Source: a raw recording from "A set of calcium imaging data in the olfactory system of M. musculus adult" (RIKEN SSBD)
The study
In vivo two-photon GCaMP imaging of the adult mouse olfactory system, from sensory neurons to mitral/tufted (M/T) cells, comparing activity during nasal airflow and during odors at several dilutions.

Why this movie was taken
It is one trial of a concentration series that also includes octylamine, other 'Pna' dilutions and a no-odor blank. The odor is 'Pna' (probably phenethylamine) at 1:100; name and dilution are inferred from the file label. The mouse is living and tracheotomized, with artificial sniffing at one cycle per 0.6 s (inferred). GCaMP3 reports calcium in M/T cells (dendrites in glomeruli, inferred); no label marks individual structures. Both panels show the same 509 x 24 µm strip, 0.66 µm per pixel. Top, gray: fluorescence at fixed contrast, lightly smoothed. Bottom: dF/F against the mean of 48-53 s, 4 µm blur; black no change, red +30%, yellow +80%, white +150% or more, blue -25%, cyan -50%. Detector offset is not subtracted, and motion and bleaching are not corrected. The 207 frames, 0.106 s apart, each average 3 scans and cover 48.0-69.8 s of a 73 s recording. Stimulus times are not recorded; odor onset near 55 s is only inferred.

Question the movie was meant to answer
Does M/T-cell calcium in this strip change around the odor presentation, and if so where, when, in which direction, and with what relation to the sniff cycle?

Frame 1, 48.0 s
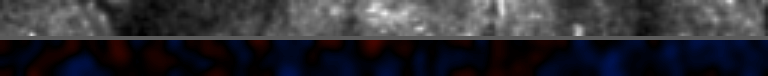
Mitral and tufted (M/T) cells, the output neurons of the olfactory bulb, fill this strip with what are probably their dendritic tufts. In each glomerulus, those tufts receive glutamate from sensory axons that generally share one odorant receptor, while periglomerular and short-axon cells inhibit both sides of the synapse. M/T calcium therefore reflects excitation minus local inhibition and can rise or fall. Other work shows that airflow alone can drive sensory neurons, partly through mechanosensitivity, so artificial sniffing every 0.6 s may impose a rhythm before any odor arrives. The trial asks how Pna, probably phenethylamine, changes that activity; amines like this strongly engage trace amine-associated receptors, whose glomeruli cluster in the dorsal bulb.

The M/T cells are now near their pre-odor baseline. Resting GCaMP3 fluorescence is uneven, with brighter, mottled stretches that are probably neuropil rich in labelled dendrites, separated by dim gaps that could be glomerular borders, vessels or sparsely labelled tissue. Departures from the reference are weak, patchy and of both signs, with slightly low values more common toward one end. They look mostly like noise, though a sniff-phase difference or slight motion could contribute; one frame cannot reveal a rhythm.

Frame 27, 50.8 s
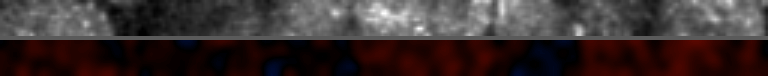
Before the inferred odor onset, the M/T cells are fluctuating together in a rhythm of 0.60 s, which matches the artificial sniff. Calcium signal peaks near 48.4, 49.0, 49.6, 50.2 and 50.8 s and falls between them, swinging only about 5% to either side of the reference. That is what sensory axons would produce if airflow made them excite M/T dendrites once per sniff.

Coupling differs by territory. Both ends of the strip and the central neuropil swing by about 5%, while the dim stretch and the neuropil beside the bright process move by only about 1%. The neuropil beside the process is as bright at rest as the ends, so its weak rhythm suggests that glomeruli differ in airflow sensitivity. This orderly coherence replaces my earlier reading of mostly noise. Slight movement in depth with each cycle could still contribute. The resting pattern holds, and no sustained response has begun.

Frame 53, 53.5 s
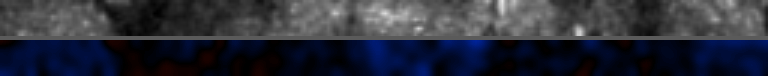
The M/T cells keep following the sniff around baseline, with no sustained response. Their calcium peaks near 51.4, 52.0, 52.6 and 53.2 s and sinks near 51.1, 51.7, 52.2, 52.9 and 53.5 s, most clearly in the central neuropil and at both ends. The interval stays close to 0.6 s with no slower wave, which strengthens the airflow reading: sensory axons probably excite the tufts once per sniff, and calcium decays before the next. A no-odor trial of the same strip shows the same rhythm at the same strength, so it needs no odor.

Coupling is uneven. The dim stretch beside one end barely cycles, perhaps because it holds few labelled dendrites. The neuropil beside the bright process has a very small rhythm that peaks about 0.2 s after its neighbours, so it can dip while they rise. A later sniff phase, from slower input or local inhibition, fits better than a lack of drive. Landmarks barely shift sideways, but depth motion remains possible.

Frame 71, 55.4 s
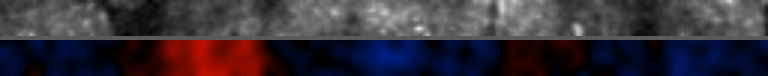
M/T dendrites in one patch of the dim stretch have just been strongly excited, probably the first odor response. Their calcium is near baseline until 55.2 s, begins to rise at 55.3 s and averages about 18% above it at 55.4 s, far beyond the 4% or so of earlier fluctuations here. The patch is about 70 µm wide, a plausible glomerulus, so odor-activated sensory axons are probably releasing glutamate onto its tufts. The rise falls close to the inferred onset, but one frame cannot show whether it will last. Its confinement argues against whole-field motion, and a no-odor trial shows no such jump. I suggested this stretch held few labelled dendrites; it clearly holds responsive ones.

Elsewhere the sniff rhythm continues: calcium is raised at 53.8, 54.4 and 55.0 s, and low at 54.1, 54.7 and 55.3-55.4 s. The central neuropil is low now, but that matches its usual trough, so odor-driven inhibition is not yet shown. A faint rise beside the bright process remains within flicker.

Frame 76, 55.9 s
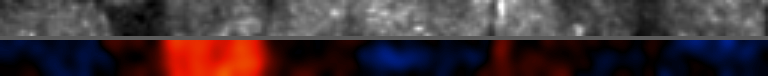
The responding glomerulus is now being driven again on a second sniff, so the odor response has lasted beyond one cycle. Averaged across its M/T dendrites, calcium reaches about 26% above baseline by 55.5 s, sags to 17% by 55.8 s, then jumps to 33% at 55.9 s; the strongest tufts reach almost 40%. Upstrokes about half a second apart fit the 0.6 s cycle: each inhalation probably brings a fresh volley of sensory glutamate before GCaMP3 and dendritic calcium have recovered, so signals begin to summate. The sharp, stable edges over about 70 µm support a single glomerulus.

Its upstrokes at 55.4 and 55.9 s come while the tissue at both ends is still in its trough; the opposite end peaks only at 55.6 s. Before odor the patch's weak rhythm kept step with the ends, so odor drive now leads the airflow rhythm, perhaps because strongly activated axons fire earlier in the sniff.

The central neuropil and the far end only regain baseline at 55.6-55.7 s instead of rising above it. Lateral inhibition could have blunted that one peak, though a single weak cycle is poor evidence. The bright process is about 10-15% raised from 55.6 s and the adjoining neuropil less, possibly a smaller second response.

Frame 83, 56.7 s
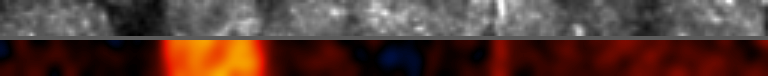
The responding glomerulus is still accumulating calcium sniff by sniff. Averaged over its M/T dendrites, calcium rises from 33% above baseline at 55.9 s to 46% by 56.1 s, sags to about 27% by 56.4-56.5 s, then climbs to 50% at 56.7 s, near 60% in the strongest tufts. This third upstroke comes about 0.6 s after the second. The trough sits well above the previous one (17%), so sensory glutamate is probably returning before dendritic calcium and GCaMP3 recover. Peaks gain less each time, perhaps nearing a plateau. A small interior zone rises in step but less far, suggesting unequal input or labelling among tufts.

The bright process and its adjoining neuropil now stay about 10% raised at 56.5-56.6 s, while both ends are near their trough. This strengthens the case for a weaker second response, perhaps in more than one glomerulus. The far end peaks at about 10-13% at 56.2-56.3 s, higher than its earlier airflow peaks.

The central neuropil reaches baseline or slightly above at 56.3 s, weakening my suggestion of sustained lateral inhibition.

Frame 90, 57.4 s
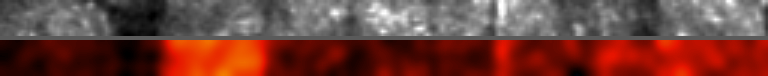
The strongly responding glomerulus has reached at least a brief plateau: excitation arriving with each sniff now roughly replaces the calcium cleared between sniffs. Averaged over its M/T dendrites, calcium falls from 50% above baseline at 56.7 s to about 27% at 57.0 s, then returns to 50% at 57.3 s before sagging again. Peak and trough match those of the previous cycle, so the earlier summation has stopped, perhaps because local inhibition, receptor adaptation or calcium clearance balances the input.

M/T dendrites at the far end, around and beyond the second dim gap, are now more strongly excited. Their calcium peaks near 13% at 56.8-56.9 s but reaches 22-23% by 57.4 s over more than 100 µm. The opposite end reaches only about 7%, no more than in earlier airflow peaks, which argues against uniform motion and suggests slower odor recruitment, perhaps of more than one glomerulus. The next cycles must show whether it persists.

The central neuropil dips at 56.7 and 57.2 s but recovers to about 10% each time, so sustained inhibition remains unsupported.

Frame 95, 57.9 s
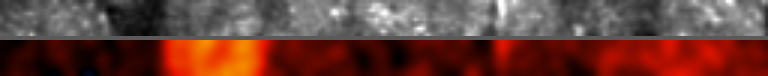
The strongly responding glomerulus is driven through another sniff, but recovers slightly less. Averaged over its M/T dendrites, calcium falls to 25% above baseline at 57.6 s and returns to 45% by 57.8-57.9 s, below the 50% of the last two peaks. One smaller peak could be chance, or the first sign that sensory input is adapting.

The second response, at the far end, has persisted: its calcium sags to roughly 10% by 57.7 s but rebounds to 18-20% by 57.9 s. It peaks about 0.1 s after the strong glomerulus, yet almost together with the airflow peaks at the opposite end. The strong glomerulus is therefore the one that is early, as expected if strong odor drive recruits its axons sooner in the sniff. The neuropil beside the bright process is later still: it is highest, near 19%, at 57.5 s, while both other regions are falling, and ends sharply at that process. It is therefore probably a separate glomerulus with its own sniff phase.

The opposite end and central neuropil only touch baseline at 57.7 s, then recover, so they show an ordinary airflow trough and no inhibition.

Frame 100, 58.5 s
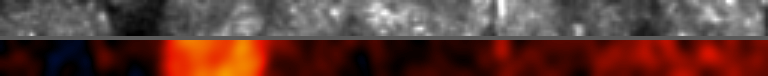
The strongly responding glomerulus is still following the sniff rather than holding steady excitation. Averaged over its M/T dendrites, calcium falls from 45% above baseline at 57.9 s to 25% by 58.3 s, then recovers to 44% by 58.5 s. Peak and trough are close to those of the last cycle but remain below the earlier 50% peaks, so drive may have slipped a little. The small interior zone again moves in step but reaches a lower level, supporting weaker input to some tufts.

The far-end dendrites fall to about 10% by 58.4 s and rebound to 15-17% at 58.5 s while still climbing, so the strong glomerulus again leads them. The neuropil beside the bright process again peaks out of step, near 58.1-58.2 s, strengthening the case for a separate glomerulus.

The opposite end and central patch dip only about 3-4% below baseline at 58.3-58.4 s, one cycle after their last low. That is no deeper than their pre-odor troughs and shares their spacing, favouring airflow rhythm over odor-driven inhibition.

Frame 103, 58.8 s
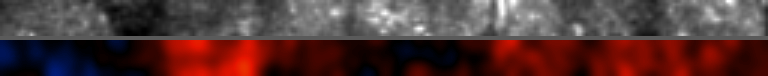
M/T dendrites in the strong glomerulus are clearing calcium between sniffs. Their average drops from 44% above baseline at 58.5 s to about 40% at 58.6 s and 23% at 58.8 s. Losing nearly half in 0.3 s is fast for GCaMP3, so sensory glutamate release probably almost stops between inhalations, perhaps helped by feedback inhibition.

The far-end dendrites peak at about 22-24% at 58.6 s, one frame after the strong glomerulus, keeping their order. The neuropil beside the bright process stays near 14-15% at 58.7-58.8 s as the other two fall. That is again about 0.6 s after its last peak and supports a separate, later-phase glomerulus.

At the opposite end, dendrites rise barely above baseline at 58.6 s, then sink about 3% below it. Airflow alone explained their troughs, but this weak peak, against 5-8% in earlier cycles, reopens a modest odor-driven suppression. Bleaching or drift could do the same. The central neuropil rises to about 12% at 58.6 s, so it is not suppressed.

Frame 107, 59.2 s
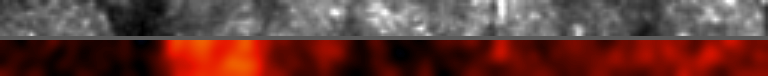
A new sniff is re-exciting the M/T dendrites in sequence. The strong glomerulus turns upward first, from an average of 23% above baseline at 58.8 s to 35% at 59.0 s and 40% at 59.1 s, before easing to 35% at 59.2 s. The tufts on the side nearer the central neuropil rise with the rest but reach a higher level, suggesting uneven sensory input within one glomerulus. Peaks have now gone from 50% through 45% and 44% to 40%, so the drive is slipping gradually; sensory adaptation or growing presynaptic inhibition would both do this.

The far-end dendrites sink to about 6-8% by 58.9-59.0 s, then reach 14-18% at 59.2 s, again about one frame late. The neuropil beside the bright process instead declines to around 8%, keeping its separate phase. The process itself stays near 18%; its position holds to about 0.1 µm, so real signal is likelier than movement.

The opposite end falls about 5% below baseline at 58.9 s but is 4% above it by 59.1-59.2 s, and the central patch dips and recovers near 59.0 s. Those recoveries favour a phasic airflow trough over a steady suppression.

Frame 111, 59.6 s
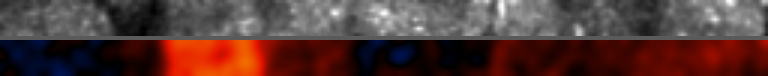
The M/T dendrites complete another sniff-locked cycle with their order preserved. In the strong glomerulus, average calcium falls from 35% above baseline at 59.2 s to 21% at 59.4 s, then climbs back to about 38% by 59.6 s as sensory glutamate probably returns. Both trough and peak are about 2 points lower than in the last cycle, continuing the slow loss of drive. The far-end dendrites reach their low, about 5%, at 59.5 s and begin recovering at 59.6 s, again one frame late, with no comparable decline.

The neuropil beside the bright process peaks near 15% at 59.3-59.4 s, while the central neuropil across that process sinks to about 4% below baseline by 59.5 s. Opposite changes across a sharp border argue against uniform depth motion and fit separate glomeruli. Lateral inhibition could contribute, but this region already lagged its neighbours by about 0.2 s before odor, so much of the difference is probably intrinsic to airflow responses.

The opposite end dips about 5% at 59.4-59.5 s and starts recovering, favouring a phasic trough over steady suppression.

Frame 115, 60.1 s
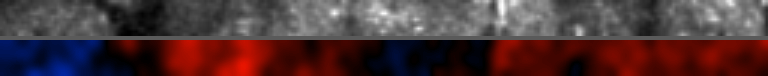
The M/T dendrites in the strong glomerulus continue to lose response a little with each sniff. Their average calcium holds near 38% above baseline until 59.7 s, then drops to 28% at 59.9 s, 22% at 60.0 s and 20% at 60.1 s. That trough is only slightly below the last ones (25, 23 and 21%), so nothing sudden has happened; peaks and troughs are drifting down together. Adaptation of the sensory neurons, growing presynaptic inhibition or slowly falling odor concentration could each do this. The tufts nearer the central neuropil stay highest and the interior stays lower, again suggesting unequal input.

The far-end dendrites still respond, peaking near 22-23% at 59.9 s, one frame late and not reduced. The neuropil beside the bright process still holds about 10% at 60.1 s as they decline, keeping its later phase.

At the opposite end, calcium only just exceeds baseline at 59.7-59.9 s, then sinks about 7% below it. Weaker peaks and deeper troughs together revive possible odor-linked suppression, but drift remains an alternative. The central patch rises to about 8%, then dips below baseline.

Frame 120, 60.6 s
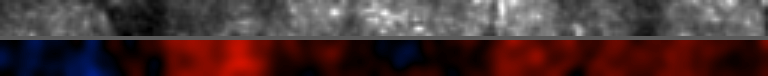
The M/T dendrites in the strong glomerulus still respond to each sniff, but their excitation keeps weakening. Average calcium climbs from 20% above baseline at 60.1 s to 36% at 60.3 s, then falls to 18% by 60.6 s. Peaks have now lost more than a quarter of their 50% maximum, in small steps. Adaptation of the sensory neurons, growing presynaptic inhibition and falling odor concentration all remain possible; in other work, glomerular habituation to longer odor exposure was traced mainly to the sensory neurons (PMC4585128).

The far-end dendrites peak at 16-19% at 60.4-60.5 s, about one frame late and slightly weaker than last cycle. The neuropil beside the bright process dims to about 6% at 60.2-60.3 s and recovers to 14% by 60.5 s, so its later phase persists and it shows no clear decline.

The opposite end rises to about 4% above baseline at 60.4 s before sinking 4% below it, again showing phasic troughs. The central neuropil likewise dips at 60.2 s and recovers by 60.4 s.

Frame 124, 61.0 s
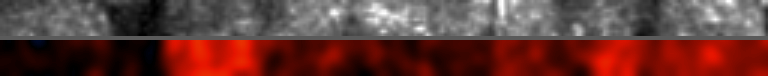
M/T dendrites in both odor-responsive regions are re-excited by another sniff, so odor drive probably continues. In the strong glomerulus, average calcium stays near 18% above baseline at 60.7 s, jumps to 29% at 60.8 s and reaches 33% at 60.9 s before easing. That is a little below the last peak (36%), so the slow decline goes on.

The far-end dendrites start from 7-8% at 60.7-60.8 s and reach 20-25% by 61.0 s, above their last peak. The sharpest rise is in tufts just before the second dim gap, at 60.9-61.0 s. Because these dendrites keep their strength, the decline looks specific to the strong glomerulus, as receptor adaptation or local presynaptic inhibition would be, and fading odor is less likely to be the whole cause.

The neuropil beside the bright process declines until 60.9 s while the others rise, preserving its separate phase. The opposite end dips about 7% at 60.7 s, then returns slightly above baseline, and the central neuropil recovers to about 8%, again fitting phasic troughs.

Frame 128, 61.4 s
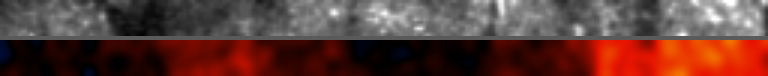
The far-end M/T dendrites have abruptly entered a much stronger response. Their calcium sags to about 12-17% above baseline by 61.2 s, jumps to roughly 25% beyond the second dim gap at 61.3 s, and reaches about 30-40% across about 115 µm by 61.4 s, exceeding every earlier peak there. Tufts beyond the gap lead and those before it follow, so two glomeruli may be involved. The sharp inner border and steady landmarks argue against motion.

In the strong glomerulus, calcium falls to 11% by 61.3 s and turns upward only to 15% at 61.4 s. The far end therefore no longer lags, so the order was not fixed. Possible causes include an odor-offset response, release from inhibition, or a synchronized external tufted-cell burst; offset timing is unknown. The same burst at nearly the same time follows two weaker Pna dilutions and is absent without odor, so a chance burst is unlikely and something tied to the stimulus probably triggers it.

The opposite end dips about 3-4% and the central patch about 2% at 61.2-61.3 s, then recover, so the sniff rhythm itself seems unchanged.

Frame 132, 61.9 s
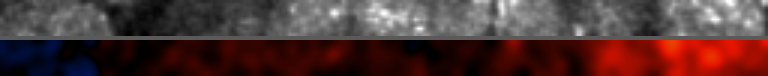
The M/T dendrites of the strong glomerulus are losing most of their odor drive, while the far-end dendrites pass the peak of a brief burst. In the strong glomerulus, this sniff lifts average calcium to only about 15% above baseline at 61.4-61.5 s, less than half the last peak, and it sinks to 6% by 61.8-61.9 s, the lowest since the response began. The peak is still on schedule, so sniffing probably continues with less sensory glutamate.

The far-end tufts reach about 40-55% at 61.5-61.7 s on both sides of the second dim gap, then fall to 16-29% by 61.9 s, still above their earlier troughs. The neuropil beside the bright process manages only about 8% where 14-16% was usual. Two regions weakening together make odor offset more likely than I allowed at 61.0 s; the far-end burst could then be a rebound from inhibition or an off response. In other work, some M/T cells respond selectively to falling odor concentration (PMC6397952), but neither cause is shown here.

The opposite end briefly rises just above baseline, then dips about 2%, a shallower trough than in the last few cycles.

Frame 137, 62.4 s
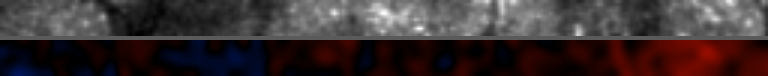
The strong glomerulus has lost its odor drive. Average calcium in its M/T dendrites skips the upstroke due near 62.1 s and slides from 6% above baseline at 61.9 s to zero by 62.2 s, then sits 2-3% below at 62.4 s, slightly deeper nearer the central neuropil. That dip is no larger than its pre-odor troughs, so an undershoot is not yet shown.

Sniffing has not stopped. M/T dendrites at the opposite end rise to about 10% and those in the central neuropil to about 15% at 62.1-62.2 s, on schedule, then fall back by 62.4 s. The opposite end's peak is well above the 2-4% it reached late in the response, so my preference for a purely phasic airflow trough was probably too strong: odor-linked suppression may have damped it and is now lifting. The central neuropil never lost its peaks, so its rise looks more like a brief extra excitation.

The far-end dendrites show only a small second lift, holding at 15-26% until 62.2 s before falling to about 5-10%. Their burst is fading, as expected for an off response or rebound. Together these changes favor odor offset near 61 s, still unconfirmed.

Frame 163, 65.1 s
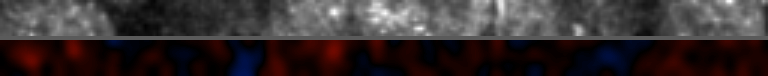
The M/T cells have largely returned to their airflow-driven rhythm, and the odor response is over. The far-end burst decays through sniff peaks of about 10% at 62.7-62.8 s and 5% at 63.3 s to cycling of about 4% around baseline from 63.8 s. No second burst appears, so the earlier one was a single transient, compatible with an off response or rebound.

The strong glomerulus returns close to baseline, except that its inner tufts, the most excited ones, average about 2% low. The same edge settles about 5% low after the two weaker Pna dilutions and not without odor, so it probably is a small real after-effect.

The opposite end keeps its 0.6 s rhythm, with peaks of about 8% at 62.8 and 63.3 s shrinking to 3-4% by 64.5-65.1 s. Its average is 3-5% raised until about 63.6 s, then settles, as a brief release from suppression would look. The neuropil beside the bright process regains its small, late rhythm, supporting an intrinsic airflow phase. About 55 µm of central neuropil next to the strong glomerulus stays about 5% raised even through troughs. This did not follow the other Pna dilutions, so drift is a likelier cause than release from inhibition.

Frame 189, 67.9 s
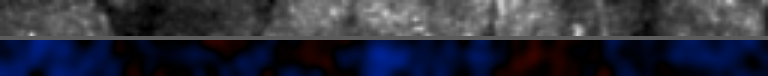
The M/T cells have settled into airflow-driven cycling, with no renewed odor response or second far-end burst. At both ends, calcium peaks weakly near 65.2, 65.8, 66.3, 66.9 and 67.5 s and sinks near 65.5, 66.0, 66.6, 67.2 and 67.8 s, so the low current frame is a trough of the 0.6 s cycle rather than new inhibition. The opposite end and central neuropil also slip slowly, their averages reaching about 4-5% below the pre-odor level. A no-odor trial slips by 1-3% as well, so bleaching or drift can explain much of this, though lingering odor-linked suppression is not excluded.

A roughly 50 µm patch of central neuropil dips deepest, about 9% at 66.1, 67.3 and 67.9 s, while the neuropil beside the bright process is mildly raised, up to 8% at 67.8 s. The latter still peaks about 0.2 s after the centre, so their opposition without an odor response supports an intrinsic airflow phase there. Across a narrow dim gap from the deep patch, the neuropil nearer the strong glomerulus stays 1-5% raised but is sinking back. The strong glomerulus itself stays near baseline, with its inner edge still about 2% low.

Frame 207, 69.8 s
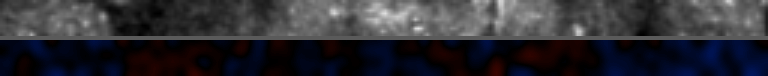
The M/T cells stay in their post-odor state, still paced by airflow, and show no renewed burst in either odor-responsive region. The central neuropil swings as expected for about one sensory volley per sniff: its calcium is 8-9% low at 67.9, 68.5 and 69.1-69.2 s, and near baseline between these troughs, reaching 5% above at 69.4 s. The strong glomerulus stays near baseline, its final faint rise within flicker.

The neuropil beside the bright process stays slightly raised, between 1 and 8%, and still cycles, peaking near 68.3, 68.9 and 69.5 s, about 0.2 s behind the centre. It therefore combines a late airflow phase with a slow elevation. A no-odor trial drifts up by 2-3% here too, so the elevation need not follow the odor.

The far-end dendrites peak at 2-5% near 68.1 s and about 5% at 68.6 s, reach only baseline near 69.3 s, and dip about 5% at 69.1 and 69.6 s. This is the ordinary rhythm on a slightly lowered average, which residual inhibition or bleaching could cause.

Overall, this trial supports localized odor excitation superimposed on airflow rhythm. Odor-driven suppression and the trigger of the late far-end burst remain unproven.

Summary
M/T cells receive glutamate from sensory axons within glomeruli, while local interneurons inhibit both partners, so their calcium reports excitation minus inhibition. From 48 to 55 s, M/T calcium swung by about 5% every 0.60 s at both ends and in the central neuropil, and by about 1% elsewhere, consistent with airflow driving sensory neurons once per sniff. At 55.3-55.4 s, dendrites in one patch about 70 µm wide, probably a glomerulus, were abruptly excited. Their average calcium built over three sniffs to 50% above baseline by 56.7 s (60% in the strongest tufts) and kept cycling, as each sniff probably renewed glutamate release before calcium cleared. Peaks then fell steadily, from 50% at 57.3 s to 33% at 60.9 s. Far-end dendrites responded more weakly, near 20%, without a clear decline. They kept the airflow phase, while the strong glomerulus ran about 0.1 s ahead. At 61.4-61.7 s they burst to 40-55% as the strong glomerulus collapsed to baseline by 62.2 s. Both regions were near baseline by about 64 s, and weak cycling continued to 69.8 s.

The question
The movie answers this largely. M/T calcium changes near the inferred onset in one glomerulus, more weakly at the far end and beside the bright process, and again in the far-end burst. The clear changes are increases. A no-odor trial of the same strip keeps the 0.6 s rhythm but shows neither the strong response nor the burst, and both recur with two weaker Pna dilutions, which supports odor as the cause. The strong response was no larger here than at 1:8100, so it may be near saturation. Sniff locking is clear in period, although neither airflow nor odor valve was recorded. Suppression is not established: the opposite end's average slipped to about 2% below baseline by 60 s and rebounded to 5% above at 62.4 s, but the blank also shifts by a few percent. Each condition was checked in a single trial, uncorrected depth motion could add to the weak rhythm, and the unsubtracted detector offset can understate dF/F in dim tissue.

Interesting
1. The far-end dendrites burst as the strong glomerulus faded (61.3-61.7 s). This could be an off response, release from inhibition or a synchronized external tufted-cell burst. The burst is certain and recurs at nearly the same time with other Pna dilutions, so it is tied to the stimulus; its cause is not known. Vary odor duration with recorded valve times, then block GABA receptors locally.

2. The strong glomerulus lost about a third of its peak, sniff by sniff, while the far end did not. The same decline appears at weaker dilutions. This suggests glomerulus-specific adaptation or presynaptic inhibition, with moderate confidence because odor concentration was not measured. Image sensory terminals and M/T dendrites together, with a GABA-B blocker.

3. The neuropil beside the bright process peaks about 0.15-0.2 s after the airflow rhythm at the opposite end, before, during and after odor. The lag before and after is also present without odor, so it is probably an intrinsic, later sniff phase of a separate glomerulus. I am confident of the lag, less of its origin. Record airflow, vary sniff rate and correct motion with a calcium-insensitive marker.

